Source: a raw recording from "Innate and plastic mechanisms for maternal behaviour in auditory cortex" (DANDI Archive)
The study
Isolated mouse pups emit ultrasonic distress calls, and virgin females can learn to retrieve them while co-housed with a mother and litter. The authors imaged calcium in excitatory or inhibitory neurons of female auditory cortex during tones, pup calls and calls morphed to be faster or slower, to ask how much call sensitivity is innate and how experience and oxytocin shape it.

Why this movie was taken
It is one of many recordings comparing animals before and after co-housing. This virgin C57BL/6 female was co-housed while slowed calls were played, tested for retrieval every 12 h, and imaged in vivo 24 h after first retrieving. Morphed calls (changed interval between syllables) were played during imaging; sound times are not stored. One grey panel: two-photon imaging of a calcium indicator (name not recorded) in excitatory neurons; a cell brightens as calcium rises with firing. The 59.14 s excerpt (232 frames, about 0.26 s apart) comes from raw frames 938-1171 of 1220. A 3-frame running mean (0.8 s) and slight spatial smoothing blur brief events. Motion and bleaching are uncorrected; contrast is fixed within this movie; scale is not recorded; the view may be rotated or mirrored. The clip was not chosen for its content and may be uneventful.

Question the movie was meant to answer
Do excitatory neurons in this co-housed female's auditory cortex respond to pup calls of altered tempo, and if so, which cells and how?

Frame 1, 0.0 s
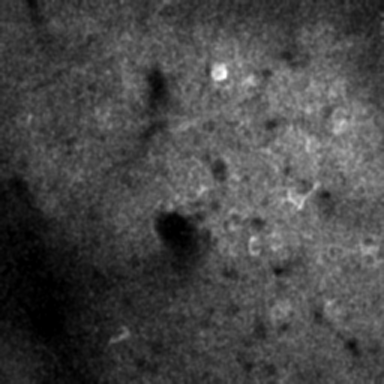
Excitatory neurons of this female's auditory cortex sit in a dense mesh of their own dendrites and axons, and the calcium indicator reports firing because each spike opens voltage-gated calcium channels. The neuropil glows diffusely. Most somata barely stand out from it, as expected of cortical excitatory cells, which typically fire sparsely. A few show as rings or a crescent of cytoplasm around a dim centre, probably the nucleus, from which such indicators are usually excluded. Short bright processes, one bent into a V, are probably dendrite segments crossing the optical plane. Blood vessels, which lack indicator and absorb light, probably cause the large dark gaps and the shaded flank; smaller dark spots may be vessels in cross-section or unlabelled cells.

One compact soma is bright throughout, including its centre. It could be firing, but a steadily bright, filled cell often overexpresses indicator or is unhealthy, and one frame cannot separate these.

Sound reaches these cells through the auditory thalamus and local circuits. In other work, co-housing and oxytocin, partly by adjusting inhibition, reshape responses to pup calls. The test is whether calls of altered tempo raise calcium in particular cells. For now the network looks quiet, with no widespread somatic activation, though a baseline needs later frames.

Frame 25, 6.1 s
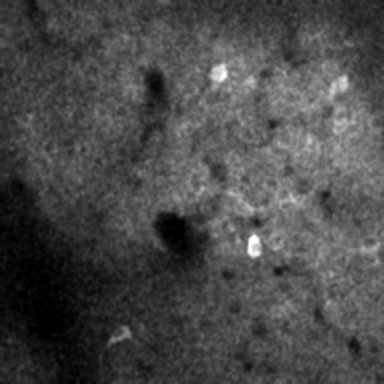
Two excitatory neurons have probably fired bursts, one after the other. The first is a spindle-shaped cell at the far corner: its soma and a long tapering process, probably a dendrite, are absent at 1.3 s, light up from 1.8 s, peak at about 2.3 s and fade over the next 3-4 s. The crescent-shaped neuron near the large dark vessel follows. It stays dim through 4.4 s, is intensely bright by 5.1 s and remains so at 6.1 s, its nucleus dimmer than the cytoplasm. Spikes would open calcium channels faster than pumps and buffers can clear the calcium, and the indicator itself decays slowly, so the glow outlasts the firing. Vessels hold position and the crescent cell's ring-shaped neighbour barely changes, arguing for sparse, cell-specific firing.

Smaller signals follow on the far flank: a ring-shaped soma at 4.1-4.9 s and a different soma from 5.6 s. A short branched process near the shaded flank brightens by 6.1 s.

The V-shaped process faded within about a second while the crescent cell also dimmed, so a small focus change could explain both. The compact bright soma hardly varies, favouring high indicator expression, perhaps with poor health, over firing. Without sound times, none of this can be tied to a call.

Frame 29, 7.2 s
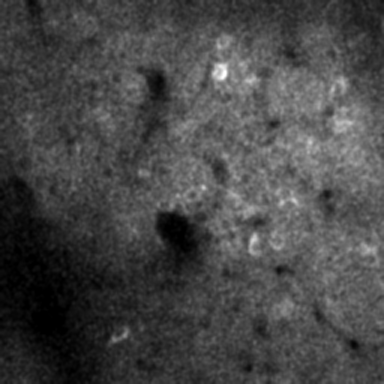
The crescent-shaped neuron is clearing the calcium from its burst, with pumps and exchangers probably outpacing entry now that firing has slowed or stopped. Its soma falls steeply between 6.4 and 6.7 s, then more slowly to a thin cytoplasmic crescent by 7.2 s. The smoothed fall combines calcium removal with the indicator's own unbinding. The soma toward the far flank dims over the same second, so the two cells may share a drive, though two cells could coincide by chance.

The short branched process near the shaded flank peaks at about 6.7 s and then fades, probably a calcium transient in another neuron, since it rises while the crescent cell falls. An oblique process above the crescent cell is clearest at 6.4-6.7 s and has nearly faded by 7.2 s. By then the compact soma shows a dim centre and vessel outlines change, suggesting a small focus shift. A ring-shaped cell that appears just above the compact soma at 7.2 s could reflect that shift or be starting to fire. Most of the crescent cell's decline came earlier, so it is probably real.

The compact soma's dim centre weakens the idea that it is a filled, unhealthy cell.

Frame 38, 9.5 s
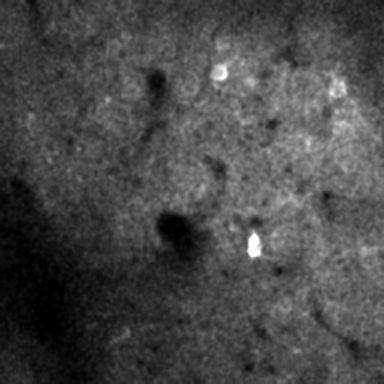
The crescent-shaped neuron is firing again, probably in a longer or stronger bout than before. Its calcium reaches a low at 7.7 s, barely recovers by 7.9 s, then climbs from 8.2 s to its brightest at 9.5 s. That climb outlasts the 0.8 s averaging, so calcium from successive spikes is probably accumulating faster than the cell can clear it. Its dim nucleus is visible at 8.2 s and disappears later as the signal saturates the display, so it need not mean calcium or indicator entered the nucleus.

The ring-shaped neighbour fades as this cell brightens. A small focus shift may explain the fading, but hardly such a large, sustained rise in the other cell. The soma just above the compact one has probably fired a burst of its own: it rises within about half a second to a peak at 7.7 s, then falls quickly at first and more slowly afterward, still slightly raised at 9.5 s. The far-flank soma that brightened near 6 s probably lights up again at 9.2-9.5 s, now as a clear ring, after the crescent cell's rise began. Activity therefore remains sparse and staggered across at least three cells. The crescent cell's two bouts, starting roughly 3-4 s apart, could reflect repeated calls or spontaneous bursting; sound times are needed to decide.

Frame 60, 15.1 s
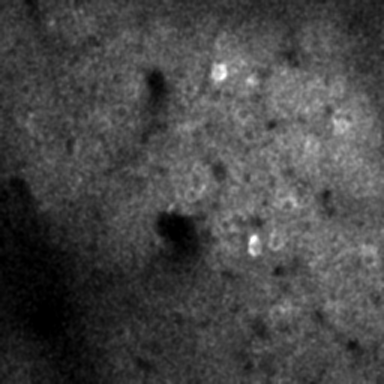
The crescent-shaped neuron has ended a long calcium elevation and is now clearing it. Its soma stays at or near display saturation from 9.5 to 13.3 s, narrows slightly by 14.1 s, and by 15.1 s has dimmed enough to show the nucleus again. Including the climb from 8.2 s, calcium stayed high for about 6 s, much longer than in the first bout, so the cell probably kept firing or fired repeated bursts; saturation would hide separate peaks.

The ring-shaped neighbour and blurred vessel outlines appear together at 11.3 s and again at 15.1 s, indicating a recurring focus shift. Because the crescent cell stayed bright at 11.3 s, its later fall is probably mostly calcium removal.

The far-flank ring-shaped soma lost most of its signal by 10.5 s. The short branched process near the shaded flank flared again, peaking at about 10.2 s and fading by 11.3 s, as it did near 6.7 s, so it probably belongs to a neuron with its own repeated transients. Such staggered, unequal episodes show no shared response; sustained drive from slowed calls and spontaneous firing both remain possible.

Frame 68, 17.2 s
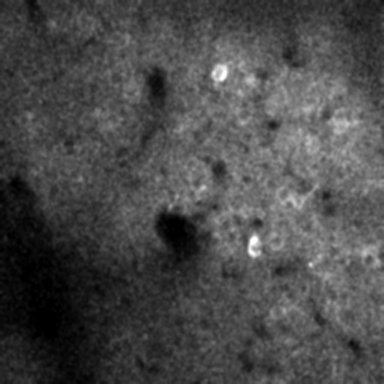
The crescent-shaped neuron clears most of its calcium, then probably fires a third bout. Its soma falls to a faint ring by 15.9-16.1 s, is still dim at 16.4 s, and is bright again at 16.9-17.2 s around a dark nucleus. This faster rise than fall fits spike-driven entry followed by slower removal. The bouts began near 4-5, 8 and 16.5 s, so they show no steady rhythm that would suggest locking to repeated calls, though call times are unknown.

A focus shift accompanies the rise: the ring-shaped neighbour fades, and the compact soma changes from nearly filled to a clear ring. The V-shaped process returns with different branches in view and a longer arm, which supports a focus change as the cause of its earlier fading. Focus may therefore exaggerate the crescent cell's rise. The compact soma's dark nucleus further weakens the unhealthy reading. Neighbouring somata show no matching surge.

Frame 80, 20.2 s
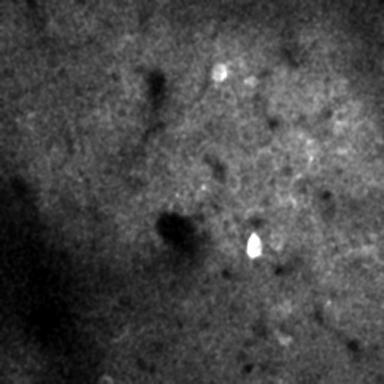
The crescent-shaped neuron ends its third bout quickly and then fires again, harder. Its soma dims to a faint ring by 18.2 s, climbs through 18.7 and 19.2 s, and saturates at 19.7-20.2 s. The roughly one-second climb again suggests calcium from successive spikes adding up faster than it is cleared. One end of the soma tapers, probably where a dendrite leaves a pyramidal cell. This fourth bout starts only about 2 s after the third, so the intervals remain irregular.

A short branched process near the shaded flank lights up at 17.7 s, peaks at 18.2 s while the crescent cell is at its low, and fades away by 20.2 s. Its quick rise and slower decay fit a calcium transient in another neuron's dendrite or axon, though a focus shift could contribute, since the V-shaped process loses its long arm and the compact soma fills in again. The small soma beside the compact one brightens modestly by 19.7 s, but most somata stay quiet.

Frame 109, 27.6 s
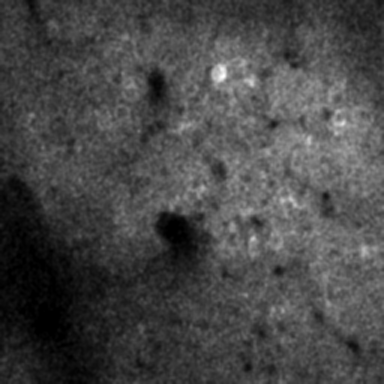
The crescent-shaped neuron starts to clear its fourth bout, probably fires again briefly, and later fires a fifth bout. Its soma dims from 20.2 s to a partial low at 21.5 s, rises again to a smaller peak near 22.3 s, then shows cytoplasm around a dim nucleus at 22.8 s and is faint by 24.1 s. The re-rise suggests a short return of spiking before pumps removed the remaining calcium, though the ring-shaped neighbour weakens just then, so a focus shift may contribute. The cell is intensely bright again by 25.1 s, stays bright at 26.4 s and is a faint outline by 27.6 s, brightest at its tapered end. That fall is quick, perhaps because less calcium had built up, though a small focus shift may add to it.

The ring-shaped neighbour stays visible as the fifth bout begins, so unlike in earlier bouts, focus alone is a poor explanation for the rise. The roughly 6 s since the fourth onset keeps the timing irregular.

Another ring-shaped soma near the far edge, not the one active near 6 and 9.5 s, becomes only modestly clearer by 27.6 s, and no other soma follows the crescent cell. Activity remains dominated by one neuron, with no evidence yet of a shared call response.

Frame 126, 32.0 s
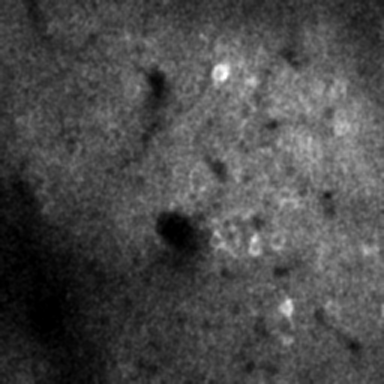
The crescent-shaped neuron fires a sixth bout, and a second neuron farther from the large vessel probably joins late. The crescent cell nearly vanishes at 28.4 s, shows a cytoplasmic ring at 29.2 s and is near saturation by 29.7 s. It stays bright through 31.2 s, suggesting continued spiking, then falls back to a ring by 32.0 s as removal overtakes entry. The ring-shaped neighbour stays visible for much of this, so calcium again explains the rise better than focus. Its onset follows the fifth by about 4 s, still without a fixed interval.

The second soma appears modestly at 29.2 s, fades by 30.5-31.2 s, then brightens strongly at 32.0 s, with a thin process, probably a dendrite, leaving it. A focus shift contributes: several rings emerge beside the large vessel and the compact soma opens into a ring. The selective brightening still suggests firing, but the crescent cell is dimming then, so the two do not peak together.

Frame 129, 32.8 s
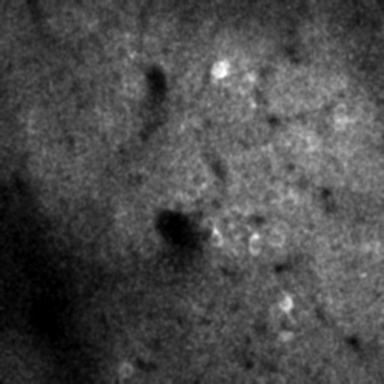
The crescent-shaped neuron keeps clearing its sixth bout. Its ring thins from 32.0 to 32.5 s, then returns at 32.8 s as a C-shaped rim, brightest at the tapered end. This small rebound is not yet a seventh bout, because the tissue is moving: vessels and somata drift together, the compact soma goes from ring to filled, and a new ring-shaped cell emerges below the shaded flank at 32.5-32.8 s. The plane is probably cutting the cells at a different depth, perhaps because the animal moved.

The second neuron stays intense through 32.5 s, with thin processes, probably dendrites, at both ends, then shows a dim nucleus within a cytoplasmic ring by 32.8 s. That change could reflect calcium removal, refocusing or both. A triangular soma beside the large vessel brightens to a peak at 32.5 s and then dims, possibly from a brief burst, though motion could produce it too. Most somata stay quiet, so there is still no shared response.

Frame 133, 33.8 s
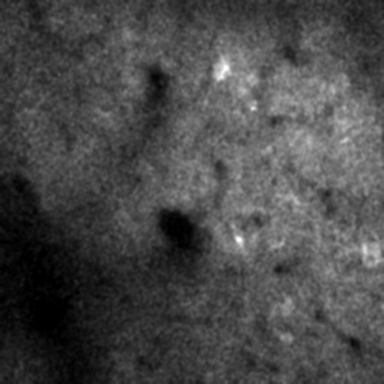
The excitatory neurons are probably not all falling silent together; the imaging plane has moved off their somata. Within about a second the triangular soma, the ring-shaped cell below the shaded flank and the ring-shaped neighbour fade or break up, vessel outlines change and the compact soma becomes irregular. Calcium removal alone would not reshape vessels. The crescent-shaped neuron shrinks to its tapered end by 33.3 s and is barely visible by 33.8 s, and the second neuron loses its ring, so their further decline mixes clearance with lost focus. The crescent cell's small rebound did not develop into a seventh bout.

A slender process with a bright swelling appears between the crescent cell and the large vessel at 33.5 s and intensifies by 33.8 s. It is probably a dendrite entering the plane, perhaps carrying a calcium transient. A far-edge structure brightens from 33.3 s; it lies well away from the far-flank soma active near 6 and 9.5 s, so it is probably a different cell. With depth changing, neither can be called a response to sound.

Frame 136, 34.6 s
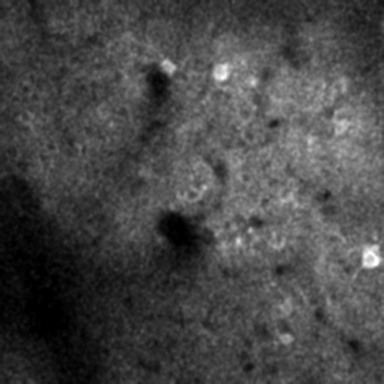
The ring-shaped neuron at the far edge has probably fired a burst of its own. Its soma, a faint outline at 33.8 s, is bright by 34.1 s and stays high through 34.6 s, with its nucleus dim inside a strongly lit cytoplasm and a thin process, probably a dendrite, leaving it. This confirms that the far-edge structure is a soma. The fast rise and held level suggest spike-driven calcium entry, with removal not yet dominating.

Depth is still drifting: the compact soma becomes a ring and then partly refills, and faint rings form next to the large vessel. Focus therefore probably sharpens the far-edge cell. A small soma beside the upper vessel also brightens from 34.3 s, about half as strongly by 34.6 s and slightly later, so it could be a second active cell, one moving into the plane, or both. What is probably the crescent-shaped neuron is back as a faint rim and has not resumed firing, so it takes no part in this activity. The bright dendritic swelling fades by 34.6 s, through calcium clearance or lost focus.

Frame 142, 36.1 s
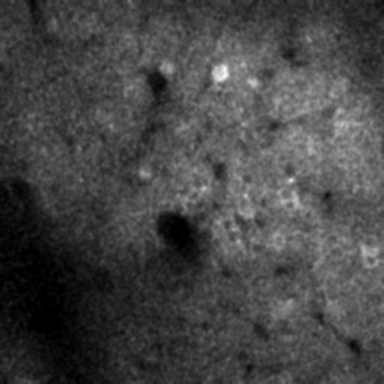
The ring-shaped neuron at the far edge has stopped firing, or nearly so, and is clearing the calcium from its burst. Its cytoplasm dims steeply from 34.6 to 35.3 s, then more slowly to a faint, broken ring by 36.1 s, and the process leaving it disappears. A fast fall with a slower tail fits removal by pumps and exchangers, read through the indicator's own slow decay. The high phase lasted only about half a second to a second, so this was probably one short burst, unlike the crescent-shaped neuron's long bouts.

Depth is still drifting: the compact soma fills in, the ring below the shaded flank and the soma beside the upper vessel fade, and a thin capillary-like line sharpens. Lost focus may therefore exaggerate the fall. A small spot beside a ring-shaped cell in mid-tissue brightens at 35.8-36.1 s, possibly an active dendrite or one entering the plane. The crescent-shaped neuron shows no new bout, and no other soma joins in.

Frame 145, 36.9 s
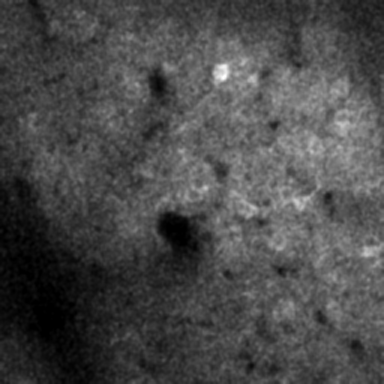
The excitatory neurons show no clear new firing; the tissue has moved again, so the imaging plane now cuts different parts of the same cells. Several structures swap together within half a second. The V-shaped process regains its long arm by 36.6 s, much as it looked at 17.2 s, while the soma beside the upper vessel and the capillary-like line fade. Calcium alone would not change a vessel's outline.

The small mid-tissue spot holds through 36.4 s and then fades as the V emerges next to it. It was therefore probably a process crossing the plane, rather than the active dendrite I suggested.

A thin oblique process becomes traceable by 36.9 s, running almost to the compact soma. It could be that neuron's dendrite, though it may only pass nearby. The far-edge soma shrinks to a flat patch, through lost focus and perhaps residual calcium removal. The crescent-shaped neuron shows no seventh bout, but at this depth a weak one could be missed.

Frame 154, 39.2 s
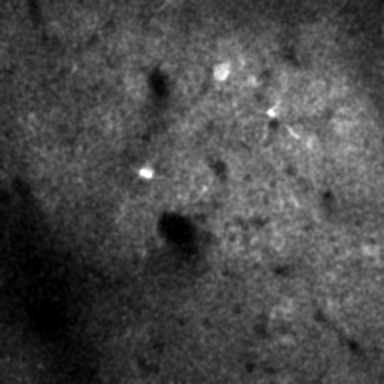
Two small neuronal structures probably take on calcium together by 39.2 s. A compact body on the near side of the large vessel brightens modestly at 37.4-37.6 s, fades by 38.4 s, then becomes intense by 38.9-39.2 s, when its two lobes merge. It is small for a soma, so it may be a thick dendrite cut across or the edge of a cell. It lies across the large vessel from the crescent-shaped neuron, so it is not part of that soma.

Over the same half second, a branched process with a bright swelling lights up beside a small vessel, with a slender segment beyond it that may be the same dendrite. Shared input could activate both structures. So could one movement bringing them into focus: the crescent-shaped neuron's faint rim comes into view at 38.4-38.9 s and is nearly lost by 39.2 s, the V-shaped process has faded and the compact soma has filled in. That rim is weak and brief, more like refocusing than a seventh bout. Brief bright spots in mid-tissue at 37.4-37.9 s could likewise be active or newly focused processes. Somata remain mostly quiet, so a call response is still unsupported.

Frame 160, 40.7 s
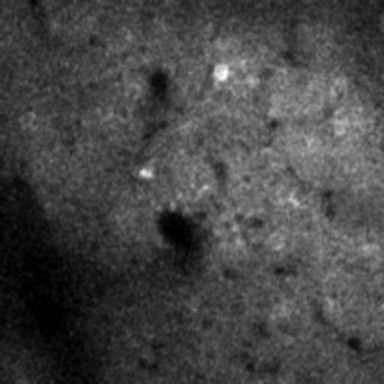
Calcium is probably being cleared from both structures that lit up together, but at different speeds. The branched process holds its brightness through 39.4 s, drops to about half by 39.9 s and is a faint remnant by 40.7 s, and the slender segment beyond it fades on the same schedule, which supports their being one dendrite or axon. The compact body near the large vessel stays intense until about 39.7 s, then shrinks to a dimmer two-lobed spot that still keeps more than half its peak at 40.7 s, although display saturation may flatten its early fall. Thin processes have more membrane, and so more pump capacity, per unit volume, so they usually clear calcium faster than thick structures.

A depth change could produce the same order, since a thin process leaves the plane sooner. The plane does move: the compact soma opens into a ring, the V-shaped process regains branches by 39.9-40.2 s, and the long oblique process reappears by 40.7 s. The neuropil beyond the small vessel looks slightly brighter, but no soma there switches on. The crescent-shaped neuron shows no new bout.

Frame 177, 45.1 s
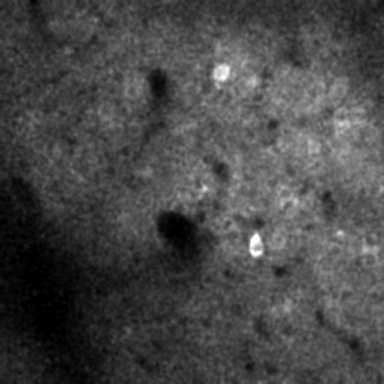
The crescent-shaped neuron has probably fired a seventh bout, its first since the one that began near 29 s. The identification rests on its position, tapered soma and ring-shaped neighbour. Its soma is indistinguishable from neuropil at 44.3 s and intensely bright by 45.1 s, with the nucleus dim inside saturated cytoplasm, as expected when a rapid volley of spikes opens calcium channels. The neighbour is visible before and during the rise, and vessel outlines change little, so focus alone is a poor explanation. The onsets are about 15 s apart, with some 11 s of apparent quiet after the sixth bout had cleared, which makes the bouts still more irregular, though drifting depth may have hidden weaker firing.

The compact body across the large vessel fades by 42.2 s, returns faintly at 43.5 s and is nearly lost by 45.1 s, through calcium clearance or movement.

A small spot toward the far flank, probably a process, appears at 44.3 s and persists, but no other soma joins in. One cell's bout does not establish a call response.

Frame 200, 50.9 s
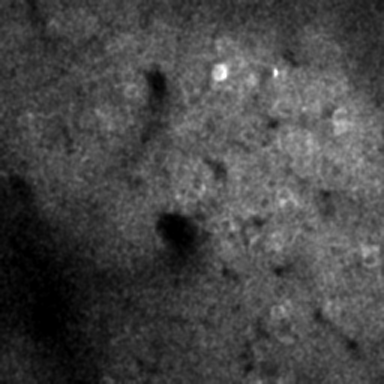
The crescent-shaped neuron fires its seventh bout in two phases and then clears the calcium. Its soma is intensely bright at 45.1-45.8 s, dims by roughly a third at 46.1-46.6 s, then climbs again and fills most completely at about 48.1 s. The re-rise to a higher level suggests renewed spiking rather than one volley simply decaying. The plane shifts near the dip, when the ring-shaped neighbour weakens, so focus may deepen it. The nucleus shows again by 48.9 s, the soma is a faint remnant by 49.9 s, and it is lost by 50.9 s. The neighbour stays visible through 49.9 s, so most of the fall is probably real removal; the final disappearance may be partly focus, because an oblique process then crosses its place and other rings sharpen.

The short branched process near the shaded flank flares at about 45.8 s, fades by 48.1 s and faintly returns at 48.9 s, probably a transient in another neuron. The compact body across the large vessel brightens modestly at 46.3-47.1 s. A far-edge ring, distinct from the cell active at 34 s, brightens briefly near 49.9 s, and a small intense spot beyond the compact soma lights up by 50.4 s, possibly an active process. These events are staggered, so a shared call response remains unsupported.

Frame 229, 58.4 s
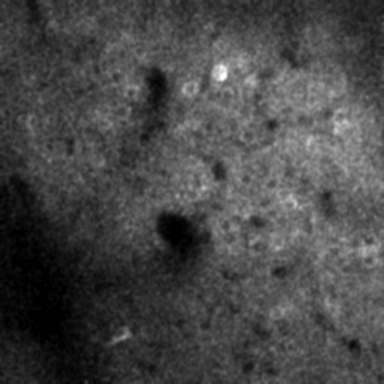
The crescent-shaped neuron has probably fired an eighth bout, then two progressively weaker ones. Its soma, lost at 50.9 s, has cytoplasm at saturation around a dim nucleus by 52.2 s and is a faint outline at 53.5-54.0 s. It brightens again at 54.8 s, thins to a C-shaped rim by 55.6 s, rises once more to a smaller peak near 56.3 s, and is lost by 58.4 s as removal outlasts firing. The plane shifts at 53.5 s, when a nearby vessel blurs and the ring-shaped neighbour sharpens, so focus may deepen that dip. The neighbour is visible on both sides of the last, small rise, but the compact soma changes between ring and filled over the same seconds, so that rise could be a weak burst or partly refocusing.

A short branched process near the shaded flank lights up from about 57.5 s, probably a calcium transient in a dendrite or axon. A ring-shaped cell beside the upper vessel shows at 52.5-54.5 s and again by 58.4 s, probably through refocusing. The intense spot beyond the compact soma is faint by 52.2 s and returns weakly near 53.3 s.

Across the excerpt, one excitatory neuron bursts repeatedly at irregular intervals while most stay quiet. Without sound times, call-driven and spontaneous firing remain indistinguishable.

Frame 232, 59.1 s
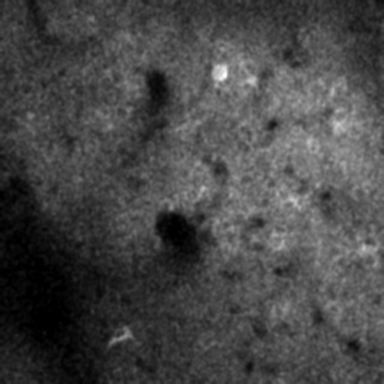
The excitatory somata stay quiet as the excerpt ends, and the crescent-shaped neuron shows no new bout. The one clearly bright process, the short branched dendrite or axon near the shaded flank, still gains brightness until about 58.9 s and stays near that level at 59.1 s instead of decaying. Its rise, spread over well over a second, is slower than its flare near 18 s, so continued calcium entry is likely, with slow removal and indicator unbinding helping to sustain the signal.

The plane is moving again: the ring beside the upper vessel fades between 58.4 and 59.1 s, while a faint ring-shaped cell appears in the neuropil toward the far edge by 59.1 s. The branched process stays bright through this shift, which modestly favours raised calcium, although its fork becomes clearer, so refocusing probably contributes. Because one process is active without any visible somatic surge, this ending adds no evidence for a shared response to slowed calls.

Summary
Spikes open calcium channels in auditory cortex excitatory neurons, and pumps and exchangers then clear the calcium more slowly, so the indicator shows each bout as a quick rise and a longer fall. One crescent-shaped neuron dominated the excerpt. It probably fired about nine bouts, starting near 4.6, 8, 16.5, 18.4, 24.8, 29, 44.5, 51.5 and 54.5 s, with further rises near 22, 47 and 56 s; some may be merged or split by display saturation and focus shifts. Elevations lasted from about a second to 6-7 s, with apparent quiet from about 33 to 44 s. A few other somata lit up, each briefly and at its own time: a spindle-shaped corner neuron near 2 s, a far-flank soma near 6 and 9.5 s, a soma above the compact one near 7.7 s, a second neuron near 32.5 s and a far-edge neuron near 34.3 s. Processes also lit up separately, including two structures together at 38.9-39.2 s. The tissue moved in depth repeatedly, notably at 32-34 and 36.6 s, so many smaller changes may be refocusing. By 59.1 s somata were quiet, with one branched process still bright.

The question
This movie does not show whether these neurons respond to calls of altered tempo, because sound times are missing. It answers only partly which cells were active. The crescent-shaped neuron is the clearest case (bright at 9.5, 17.2, 19.7-20.2 and 45.1-48.1 s), followed by the corner neuron (1.8-4 s) and the soma above the compact one (7.4-8.2 s), which rose fast and decayed slowly. The far-edge neuron at 34.1-34.6 s and the second neuron at 32.0-32.5 s are less certain because focus was drifting, although the second neuron is also active in another recording of this field. Activity was sparse, staggered and irregular, with no population-wide surge. That does not exclude call responses: in awake rat auditory cortex, sounds typically drive under 5% of neurons strongly at any instant (PMC2214813). A single animal and excerpt also cannot show an effect of co-housing.

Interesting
The crescent-shaped neuron's elevations varied widely in length while its neighbours stayed quiet, and in another recording of the same field with morphed calls it again fires long, irregular bouts. In mice trained on a sound, about 5% of layer 2/3 auditory cortex neurons answer it with prolonged bursts (PMC7459331), so a learned call response is one possibility; unusually strong input or intrinsic bursting are others. I am fairly sure of the activity, not its cause. Aligning motion-corrected traces to sounds and silent trials, then recording the cell electrically, would test this.

A compact body and a branched process, well apart, brightened together at 38.9-39.2 s. The body flares as strongly in the other recording, so its signal is probably calcium; whether the pair shares input, belongs to one neuron or was brought into view by one movement is unclear. Fast volumetric imaging with a calcium-insensitive structural marker would separate these.

The branched process near the shaded flank, visible at 0.0 s, flared near 6.7, 10.2, 18, 46 and 58-59 s, out of step with the crescent cell, without a visible somatic surge. It may be a dendrite or axon of an out-of-plane cell, or, since it hooks around a dim centre, the edge of a soma with a process. I am fairly sure the transients recur. Tracing it to its soma and imaging both together would test this.

